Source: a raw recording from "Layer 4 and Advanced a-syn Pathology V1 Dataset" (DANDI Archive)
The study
Alpha-synuclein preformed fibrils, which seed Lewy-like aggregates, were injected into mouse primary visual cortex (V1), and neuronal calcium was later imaged in vivo. The collection follows layer 4 activity 3-6 months after injection and, in other mice, an advanced stage of pathology.

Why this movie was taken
It is one of many runs, not chosen for what it shows. Live Scnn1a-Cre:GCaMP8s mouse 1157, 4 months after injection; whether it got fibrils or was a control is not stated. The run is labelled DG, read as drifting gratings; stimulus times are not stored. Two-photon imaging of GCaMP8s, mainly in layer 4 excitatory neurons; it brightens when they fire and does not label aggregates. Left: fluorescence. Right: the same field as dF/F above each pixel's 30th percentile in this clip, black 0% to white +76%; fine speckle is noise, embossed edges are tissue motion. 150 frames, 0.4 s apart (four 10 Hz raw frames averaged), 0 to 59.6 s, an excerpt (raw frames 580-1179 of 1500). Rigidly aligned and smoothed; brief events are blurred. Scale not recorded; view may be rotated or mirrored.

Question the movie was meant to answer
Which cells in this field change in calcium signal during the visual stimulation run, when, how strongly, and are the changes separate or shared?

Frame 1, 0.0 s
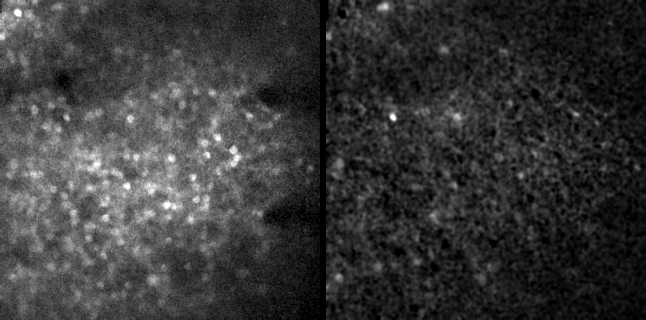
Layer 4 excitatory neurons of mouse primary visual cortex fill this field, packed as small round somata in a hazy glow that probably comes from their neurites and out-of-focus neighbours. Unlabelled gaps, with sharp-edged shadows at the margin, are probably blood vessels absorbing light or regions with few expressing cells. In V1 generally, these neurons receive thalamic visual input and pass it to other layers, and many fire best to particular grating orientations or directions. Spikes open voltage-gated calcium channels, and the calcium that enters brightens GCaMP8s, so a rise in dF/F reports recent firing. The run asks which neurons respond, and whether alone or together. The sensor does not show alpha-synuclein, and whether this mouse received fibrils is not stated.

At this moment the population is mostly near its own baseline, with sparse activity. One compact soma beside a vessel-like shadow stands out, near the top of the dF/F scale (about +76%), consistent with a recent burst of spikes. A handful of scattered cells are weakly raised, while most of the brightest somata in the fluorescence view show little dF/F, so their brightness more likely reflects indicator level or resting calcium than current firing. Without stimulus times, the active cell cannot be tied to a grating.

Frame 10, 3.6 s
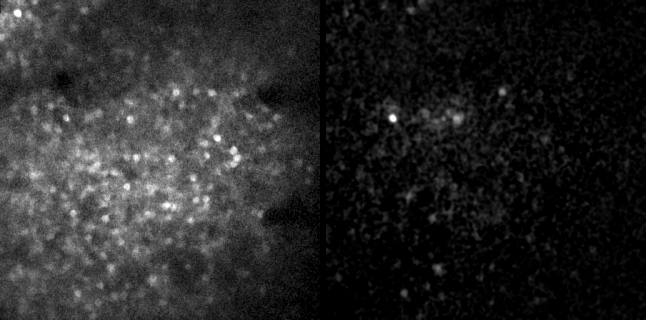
Layer 4 neurons take turns being active here, in brief, mostly separate bursts. The soma beside the vessel-like shadow falls back within about a second, stays weak, then climbs again from about 3.2 s to a strong signal at 3.6 s, so it probably fired a second burst. Between its two peaks, one soma in the bright cluster toward the far side of the field rises at 1.2 s, peaks near 1.6 s and is largely back down by 3.2 s. That cell's high resting fluorescence therefore did not stop it from responding. A third neuron at the edge of the dense region peaks near 3.2 s and is already fading.

A small patch near the vessel-side cell is raised at both of that cell's peaks and weaker between, hinting at shared drive, though two coincidences are thin evidence. Differing orientation preferences could explain the staggered timing, as could spontaneous firing. The background haze also dims by 3.6 s, perhaps from less neuropil activity or a slight focus shift.

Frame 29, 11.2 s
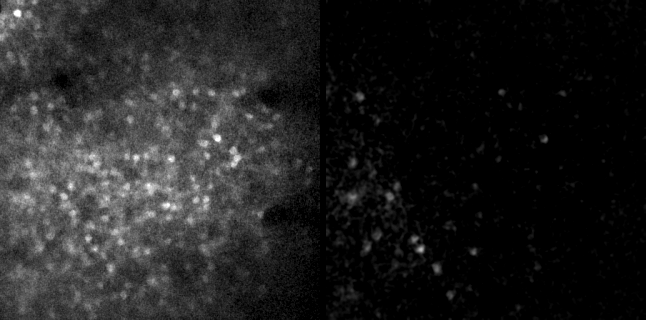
Layer 4 activity passes from one small set of neurons to another, and these sets look partly shared. The vessel-side soma stays strong through 4.8 s but is weak by 6.0 s. By then several separated somata are raised together on the far side, including one in the bright cluster, and most have faded by 7.2 s. Two adjacent somata rise modestly at 8.8 s. By 11.2 s about ten neurons are moderately raised, mostly on the side opposite the bright cluster. One at their lower edge was already up at 10.0 s, so they did not all start together.

The latest group sits in locally raised haze, which suggests common input to that patch, perhaps visual, along with neuropil activity. The field-wide haze also pulses: it dips by 10-16% at 4.0 and 8.0 s, returns within 0.8 s each time, and falls again from 8.8 to 10.0 s. The landmarks stay sharp through the dips, so field-wide neuropil calcium is a likelier source than focus, although a change in overall brightness could also do it. Without stimulus times, neither grating-driven nor spontaneous firing can be assigned to single cells.

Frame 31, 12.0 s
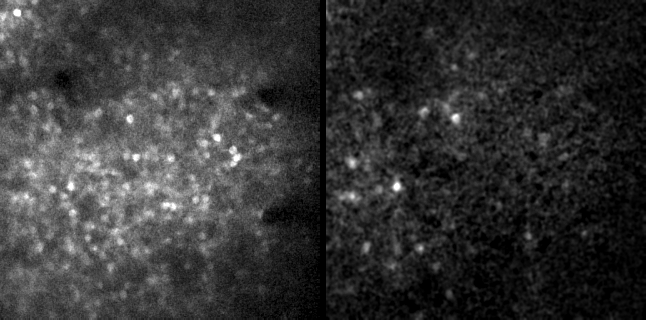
Layer 4 activity shifts from the moderately raised local group to a few strongly firing neurons. One member of that group keeps climbing, weak at 11.2 s and near the top of the scale by 12.0 s, while a soma almost touching it fades over the same interval. Such close neighbours diverging argues against local haze or tissue motion as the whole explanation and suggests separate firing, perhaps from different tuning. The group's lower-edge cells also decline, but several nearer the field margin stay raised.

Toward the vessel-like shadow, a soma outside that group appears weakly at 11.6 s and is strong at 12.0 s, when a nearby neuron has also brightened. These two late rises could reflect shared input, but one coincidence cannot show it.

Faint haze also returns across much of the field by 11.6 s, reversing the earlier dimming. Renewed neuropil activity is plausible, although a focus change could contribute.

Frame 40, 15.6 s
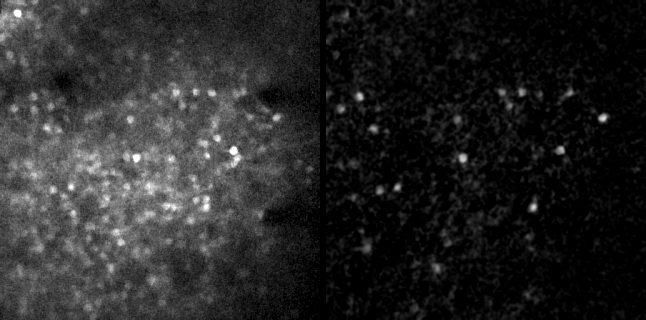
Layer 4 firing moves out of the earlier local group and into a wider, partly synchronous set of neurons. The group member that climbed at 12.0 s stays near the top of the scale through 13.6 s and is only moderate by 14.4-14.8 s, probably sustained spiking that was ending rather than one brief burst. As it declines, two somata on the far side, one in the bright cluster, appear together at 13.6 s and are strong at 14.4 s, joined by a third that was already faintly raised at 13.2 s. The neuron that brightened late at 12.0 s had faded and now peaks with them, a second burst.

By 15.2 s another scattered set is up, including a mid-field soma and neighbours along the upper edge of the dense region. The strongest cell at that moment, near the field margin, had been raised since about 12 s and only now peaks, so the new set mixes fresh onsets with an older response. Such switching fits changing visual drive onto differently tuned cells, though spontaneous co-activation could produce it too.

Haze swells at 13.6 s and drops abruptly by 15.6 s, perhaps from neuropil, yet distinct somata remain raised, so their signals are not simply haze.

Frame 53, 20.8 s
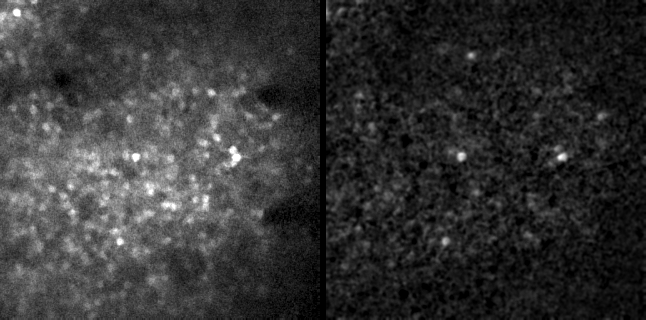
Layer 4 firing contracts onto a few strong neurons, with close neighbours firing at different times. After the scattered set at 15.6 s fades, one soma in the bright cluster reaches the top of the scale at 17.2 s and is still strong at 18.4 s, alongside a margin neuron that stays active from 15.6 s and then fades. The mid-field soma does the reverse, weaker at 17.2 s and strong again at 19.2 s, when several scattered neurons rise and the cluster cell has dropped. By 20.8 s a different soma touching that cluster cell is strong, while the first is only weakly raised. Differently tuned neighbours could produce this alternation, as could spontaneous bursts.

The whole field, including its sparsely labelled margins, dims at 16.4 s and 20.0 s and recovers within a second, as it did at 4.0 and 8.0 s. Returns about 4 s apart, without blur, fit neuropil driven by a repeated stimulus; in layer 2/3 of mouse V1, neuropil follows gratings more reliably than somata do (PMC5519560). A change in overall brightness is not excluded. Relative to its surroundings the mid-field soma does not dip at 20.0 s, so it need not have paused.

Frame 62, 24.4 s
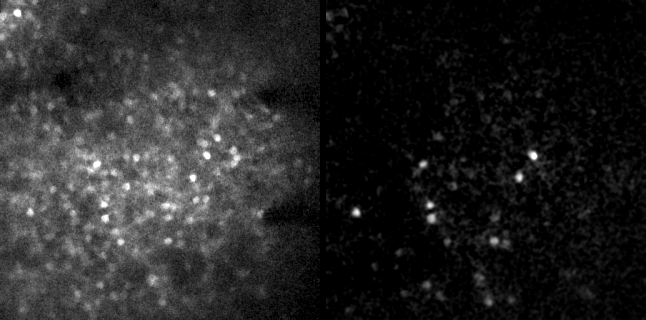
Layer 4 firing passes through three small sets of neurons in under four seconds, each a mix of shared onset and separate decay. As the mid-field and cluster somata weaken, two neurons at the lower edge of the dense region are strong together by 21.6 s, one of them already raised at 20.8 s. That one stays strong through 22.4 s while its partner fades, so it probably kept spiking longer. By 23.2 s a different neuron dominates.

At 24.0 s two adjacent somata below it and a distant one near the field margin are strong together. Neighbours can therefore fire together as well as alternate. Signal spread between the adjacent pair may contribute, but cannot explain the distant cell, so common input is plausible. By 24.4 s the pair looks slightly dimmer only because the haze around it has fallen; measured against their surroundings both cells, and the distant one, hold their level. Two somata beside the bright cluster have meanwhile risen sharply, one faintly visible at 24.0 s. They rise as the surrounding haze falls, which argues against a brightness artefact. Changing visual drive or spontaneous co-activation could produce this turnover.

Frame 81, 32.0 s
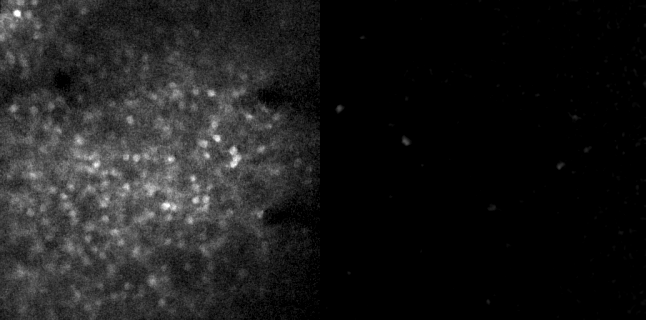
Layer 4 firing winds down from a set of about ten neurons at 24.4-25.6 s to a few weakly active cells by 32.0 s. The two somata beside the bright cluster stay strong together through 25.6 s, fall by 26.8 s, partly recover at 28.0 s and are near baseline by 29.6 s. Their matched course fits common input, visual or spontaneous. The adjacent pair instead separates: its upper cell is strong again at 28.0 s while the lower has nearly gone, so much of the signal is each cell's own. Two neurons near the field margin stay moderately raised until about 29.6 s, probably from prolonged or repeated spiking.

As these fade, two other somata rise modestly by 30.8 s and remain detectable at 32.0 s. The field brightens by about a sixth at 29.6 s and dims to its lowest by 32.0 s without losing sharpness, more consistent with neuropil calcium than with focus, though overall brightness is not excluded. Because haze adds to every soma, this dimming exaggerates the final quiet. Yet the formerly strong cells also lose contrast against their neighbours, so their own calcium did decline.

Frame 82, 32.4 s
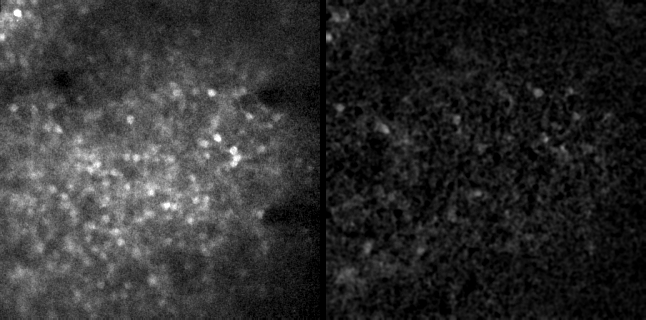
No strong new population burst appears in layer 4 over this 0.4 s, although which cells are weakly raised does change. The brighter of the two somata still detectable at 32.0 s drops back to its surroundings, while its partner, nearer the field margin, stays faintly raised. Another soma between them becomes modestly raised, along with several scattered cells elsewhere, all far below the earlier bursts.

What does rise is the haze between the cells, by about 15-29% in a single 0.4 s step and across the whole field, including its sparsely labelled margins. The somata keep their sharpness and position to within half a pixel, so a focus or tissue shift does not explain it. The rise is also larger on the side away from the bright cluster, which a simple change in overall brightness would not give. Neuropil calcium from many axons and dendrites at once is the likelier source, and its abrupt return, again close to a multiple of 4 s, would fit a stimulus onset. The few raised somata cannot yet be counted as a shared response, and the deep quiet at 32.0 s was partly a trough in this neuropil signal.

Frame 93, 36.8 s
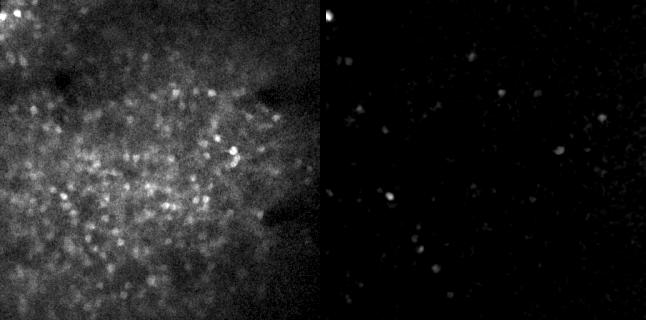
Layer 4 leaves its lull with closely spaced firing in separated neurons, which then decay at very different rates. A far-side soma beside a vessel-like shadow, the one that also fired strongly near 14 s, is strong first, at 32.8 s; by 33.2 s a soma across the field has joined it near the top of the scale. The shadow-side cell is weak by 35.2 s, while the distant one stays strong through 36.0 s and is only declining at 36.8 s. Indicator decay alone is unlikely to hold it up that long when the other faded, so it probably kept spiking. Shared visual drive or spontaneous co-activation could have started both.

Several somata below the persistent cell also rise in locally raised haze, then narrow to a short row that weakens. Two adjacent neurons in the dense region flare together at 34.0-34.4 s and fade by 35.2 s. Meanwhile a soma at the field corner rises by 34.0 s and stays raised unevenly, although edge motion may contribute. Field-wide dimming at 36.8 s exaggerates the final quiet, yet a bright-cluster soma is rising against it.

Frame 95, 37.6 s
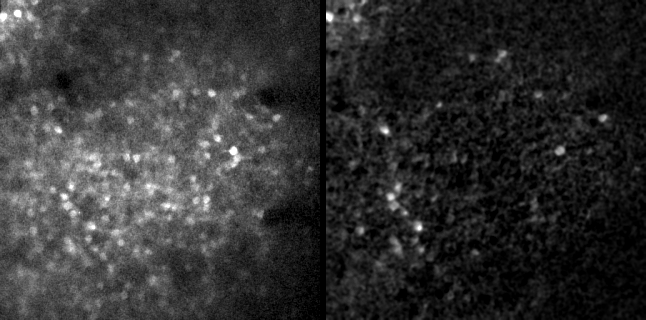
Layer 4 recruits a new local group of neurons, most of them appearing within 0.4 s. At 37.2 s the persistent cell still dominates its side of the field. By 37.6 s it is weaker but still raised, joined by somata just around it, a strong one further up and another strong one at the upper end of the row below. The older row cells fade meanwhile, so firing probably passes to different cells in the same patch. Across the field, the bright-cluster soma raised at 36.8 s is weak at 37.2 s and strong at 37.6 s, along with a pair near the upper margin. About ten somata begin together here, more than independent timing would usually give, so shared visual drive or a spontaneous co-active event probably links them.

Haze returns field-wide at 37.2 s, before most of these cells rise, so it does not by itself explain them. The field moves by less than a pixel at 37.6 s and its sharpness is unchanged, so a focus shift does not explain the group either. The raised corner somata, at the edge of the image, remain less certain.

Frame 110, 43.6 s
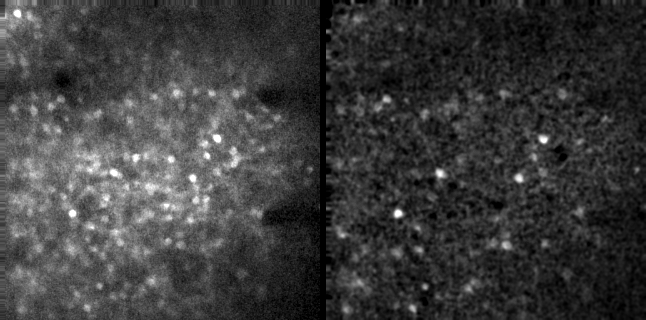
Layer 4 firing leaves the recently recruited local group and spreads to scattered neurons, each following its own course. The group is still raised at 38.4 s but weak by 39.6 s. A soma just above its upper member is strong by 39.2 s and holds until about 41.6 s, along with others further into the field. Close neighbours again hand over activity, perhaps because their tuning differs.

Another prolonged response comes from what is probably a touching mid-field pair: one is modestly raised at 39.6 s, its neighbour dominates at 40.8 s, and their merged signal peaks at 42.4 s and is still strong at 43.6 s. Such a slow build suggests repeated spiking. A lower-edge soma is strong from 40.8 s and only moderate by 43.6 s.

Another mid-field neuron is strong at 41.6 s, dimmer at 42.4 s and strong again at 43.6 s, joined by a bright-cluster soma and a distant one. Visual or spontaneous common drive could link them. Tissue shift visible at the field edge makes the corner somata's fading unreliable.

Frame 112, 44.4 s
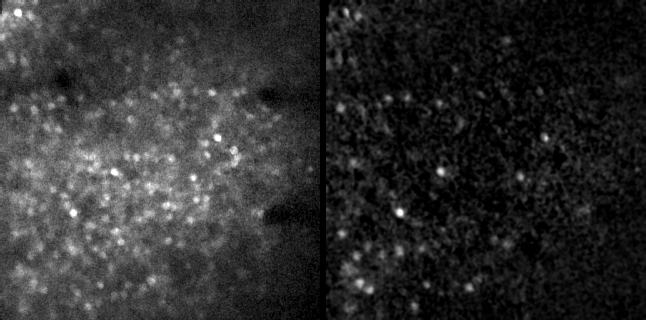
The four strongly active layer 4 neurons now diverge: two hold their calcium while two decline. At 44.4 s the distant soma and one mid-field soma are still near their 43.6 s levels, whereas the other mid-field soma and the bright-cluster soma have dropped to moderate. Their shared elevation therefore does not bring a shared decay. The sustained pair probably kept spiking, though different calcium loads or clearance could also stagger the decline.

All but the distant soma look smeared and weaker at 44.0 s, amid embossed texture and dark spots beside the bright cluster. Tissue motion explains that better than a pause in firing, since one mid-field soma is compact and strong again 0.4 s later.

Near the lower field margin, a diffuse raised patch resolves into two adjacent somata with weaker neighbours by 44.4 s. They may be a newly firing local group, perhaps with common input, but image sharpness changes and haze falls field-wide at the same moment, so their onset is uncertain.

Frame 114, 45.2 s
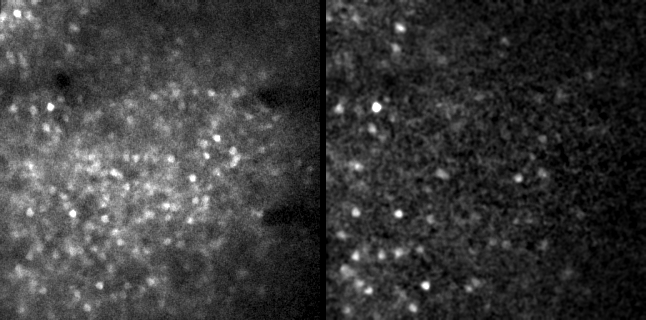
Layer 4 undergoes the broadest recruitment so far: about a dozen somata begin within one 0.4 s step at 44.8 s, and the number clearly active more than doubles from 44.0 to 45.2 s. The strongest is a newly active neuron beside a small vessel-like gap, not distinct at 44.4 s, strong at 44.8 s and at the top of the scale by 45.2 s, probably a rapid burst that was still building. A marginal soma level with the distant active cell rises more gradually, as do a lower-edge neuron and two somata beyond the gap. A common event with individual courses fits best, driven visually, by arousal or spontaneously. Tissue motion just before, at 44.0 s, could accompany a body movement, but that is a guess.

The pair that had been sustained now separates: the distant soma stays strong, while the mid-field one drops to a weak, elongated signal by 44.8 s. So fast a drop may be partly a focus shift. A row of somata above the lower-margin pair sharpens by 44.8 s and persists, which strengthens the case for local activity there, although the pair itself weakens. Haze returns field-wide, but cannot explain the compact gap-side burst.

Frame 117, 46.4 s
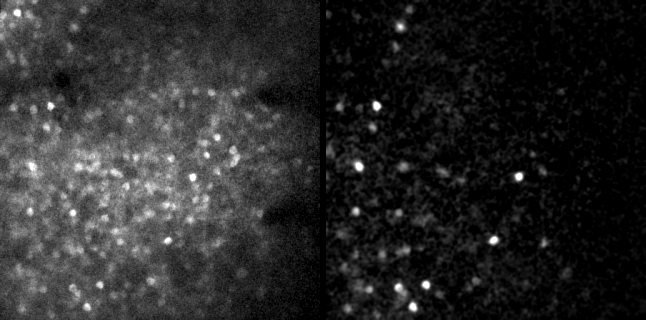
Layer 4 assembles a new set of widely separated, strongly firing neurons while an older response ends. One soma at the lower edge of the dense region is indistinct at 45.2 s, weak at 45.6 s and near the top of the scale by 46.0 s. Two neurons already moderately raised, one on the bright-cluster side and one near the opposite margin, climb to similar levels over the same interval. Their distance rules out signal spread, so common visual or spontaneous drive is plausible, although their starting points differ.

The long-active distant soma finally declines from 45.6 s and is weak by 46.4 s, while its neighbour toward the margin barely changes. The gap-side burst persists, probably through continued spiking, but the soma just below it peaks at 45.6-46.0 s and is already fading. The lower-margin row also weakens as two somata beneath it brighten. Field-wide haze falls by 46.4 s, so the bright cells' sustained signals are not haze, though the faint cells' fading may be exaggerated.

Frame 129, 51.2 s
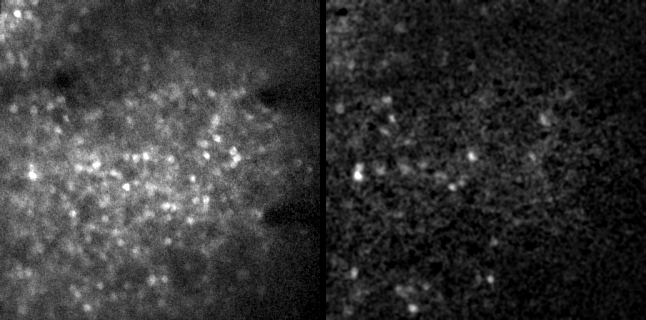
Layer 4 activity passes from the widely separated set to new local groups, in one place by handover between touching neurons. The gap-side burst and the lower-edge response decline from 47.2 s and are weak by 48.8 s. The strong margin soma fades more slowly, and by 49.6 s a soma touching it has risen; that neighbour is the brighter of the two at 50.4 and 51.2 s. The earlier set therefore shared elevation but not duration.

Three adjacent mid-field somata rise together by 48.8 s. One dominates through 50.4 s, probably by continued spiking, and all are weak by 51.2 s. A bright-cluster neuron is already strong at 48.4 s and is fading from 49.6 s. Common visual or spontaneous drive could recruit both, though signal spread may inflate the dominant cell's neighbours.

Field-wide haze sinks to a trough at 48.0 s and rebounds by about a sixth at 48.4 s without blur, again close to a multiple of 4 s, so it more likely reflects a lull and return of neuropil calcium than lost focus; strong somata persist through it. At 51.2 s haze rises again, which makes the newly raised soma near the trio and one toward the lower margin uncertain onsets.

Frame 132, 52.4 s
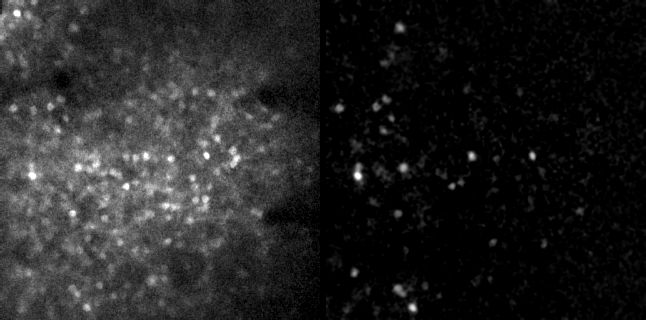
Layer 4 sustains one strong response while recruiting separated neurons and a small local group, so activity broadens before it eases. The lower of the two touching margin somata stays near the top of the scale throughout, probably through continued spiking, with its partner weaker. A mid-field soma already raised at 51.2 s and another beside the bright cluster, then barely visible, are both strong by 51.6 s. They hold through 52.0 s and ease by 52.4 s; their distance rules out signal spread, so shared visual or spontaneous drive is plausible.

Four close somata beside a vessel-like gap, some faint at 51.2 s, become distinct together at 51.6 s and weaken by 52.4 s, although sharper focus may exaggerate their onset. A neuron between the margin and mid-field somata appears later, at 52.0 s, and persists.

Haze falls steadily while these compact signals remain, strengthening the case that the mid-field rise I called uncertain was real firing. Among the lower-margin somata, one stays bright while another fades by 52.0 s.

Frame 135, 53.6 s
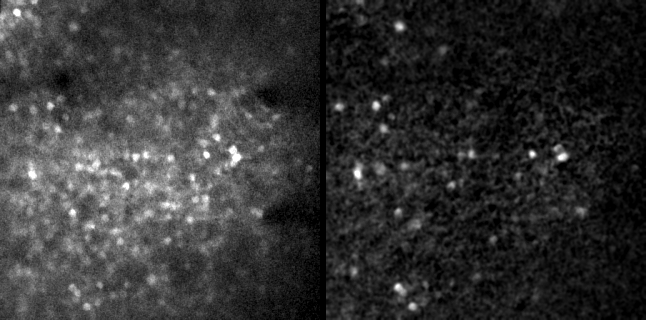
Layer 4 firing moves into the bright cluster, where two or three touching somata light up beside a neuron that was already active. They are faint at 52.8 s, modest at 53.2 s and strong by 53.6 s, with matching brightening in raw fluorescence, so real calcium entry is likely. The neighbouring soma beside the cluster peaks at 53.2 s and begins to ease as they climb, whereas the mid-field soma that rose with it at 51.6 s has already faded. Those two therefore shared an onset but not a duration. Common input could recruit the touching cells together, although signal spread may inflate their similarity.

The four somata beside the vessel-like gap now separate: one climbs to a strong signal, another peaks at 53.2 s, and the other two stay weak. The lower touching margin soma remains strong, probably through continued spiking. Haze returns field-wide, so the diffuse patch below mid-field at 53.2 s, already fading, is an uncertain response.

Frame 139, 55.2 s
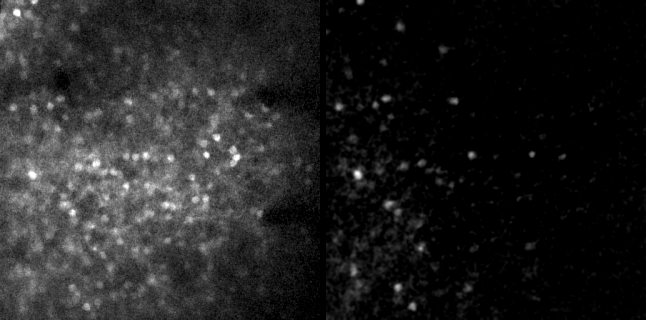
Layer 4 firing in the bright cluster ends while activity passes between close neighbours elsewhere. The touching cluster somata are still strong at 54.0 s, clearly weaker by 54.4 s and almost gone by 55.2 s, so this was probably a brief burst. The soma beside them, active earlier, declines more slowly, another shared elevation with unequal duration.

Beside the vessel-like gap, the soma that had climbed peaks near 54.0 s and falls by 54.8 s, just as its close neighbour rises and overtakes it. A similar exchange, with weaker signals, occurs lower in the field by 54.8-55.2 s. Different tuning could produce these handovers, as could spontaneous firing. A mid-field soma and the lower touching margin soma stay raised throughout, probably through repeated spiking, while the latter's partner fades.

Haze drops on the cluster side but lingers toward the opposite margin. Uneven focus or local neuropil activity could explain this, and it may exaggerate the cluster's fading.

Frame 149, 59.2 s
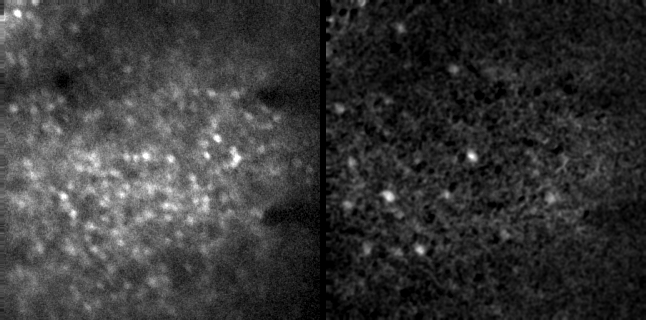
Layer 4 firing returns to the bright cluster, and nearby neurons hand activity back and forth. The lower touching margin soma stays detectable through 56.4 s but is nearly gone by 58.0 s, ending its long response. Two touching cluster somata, faint at 57.2 s, flare by 58.0 s with matching raw brightening, a second burst about four seconds after the first. They then diverge: one stays near the top of the scale at 58.4 s while its partner fades and a neighbour rises. Shared input, visual or spontaneous, may start the burst, with each cell's firing or calcium clearance setting its duration.

In the mid-field row, the soma active at 55.2 s weakens while neighbours on either side are raised at 57.2 s. They fade at different times, and the first is strong again at 59.2 s, with two somata lower down.

Field-wide dimming exaggerates the quiet at 56.0-56.4 s. Smearing and embossing at 59.2 s indicate tissue motion, making the cluster's abrupt fading uncertain.

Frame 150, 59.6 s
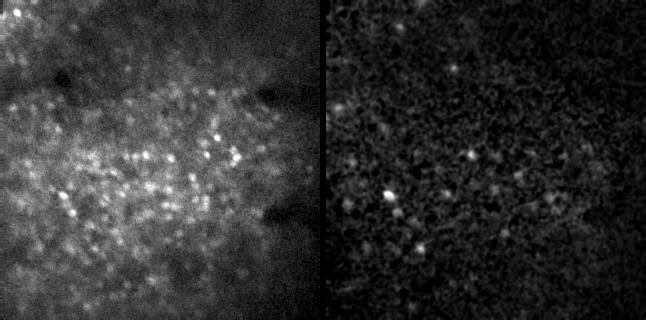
Layer 4 ends the excerpt with sparse, unequal activity rather than a new population burst. Of the three neurons strong at 59.2 s, one lower soma, probably the cell that was persistent at 33-37 s, stays near the top of the scale and is still rising against its surroundings. The mid-field soma eases a little, while the other lower one holds at a moderate level. A soma just below the persistent cell becomes modestly raised, possibly the start of local recruitment.

The embossing of 59.2 s has largely gone, although sharpness recovers only slightly. The bright-cluster cells are near baseline in this steadier image, which makes their fading more likely a real calcium decline. The faint new mid-field rises remain unreliable.

Across this minute, the neurons show both partly shared onsets and largely individual durations. The haze between them rises and falls partly on a 4 s rhythm, with troughs near multiples of 4 s, as expected if a repeating grating drives neuropil. Single somata do not clearly follow that rhythm, so for each cell visual drive and spontaneous co-activation remain inseparable.

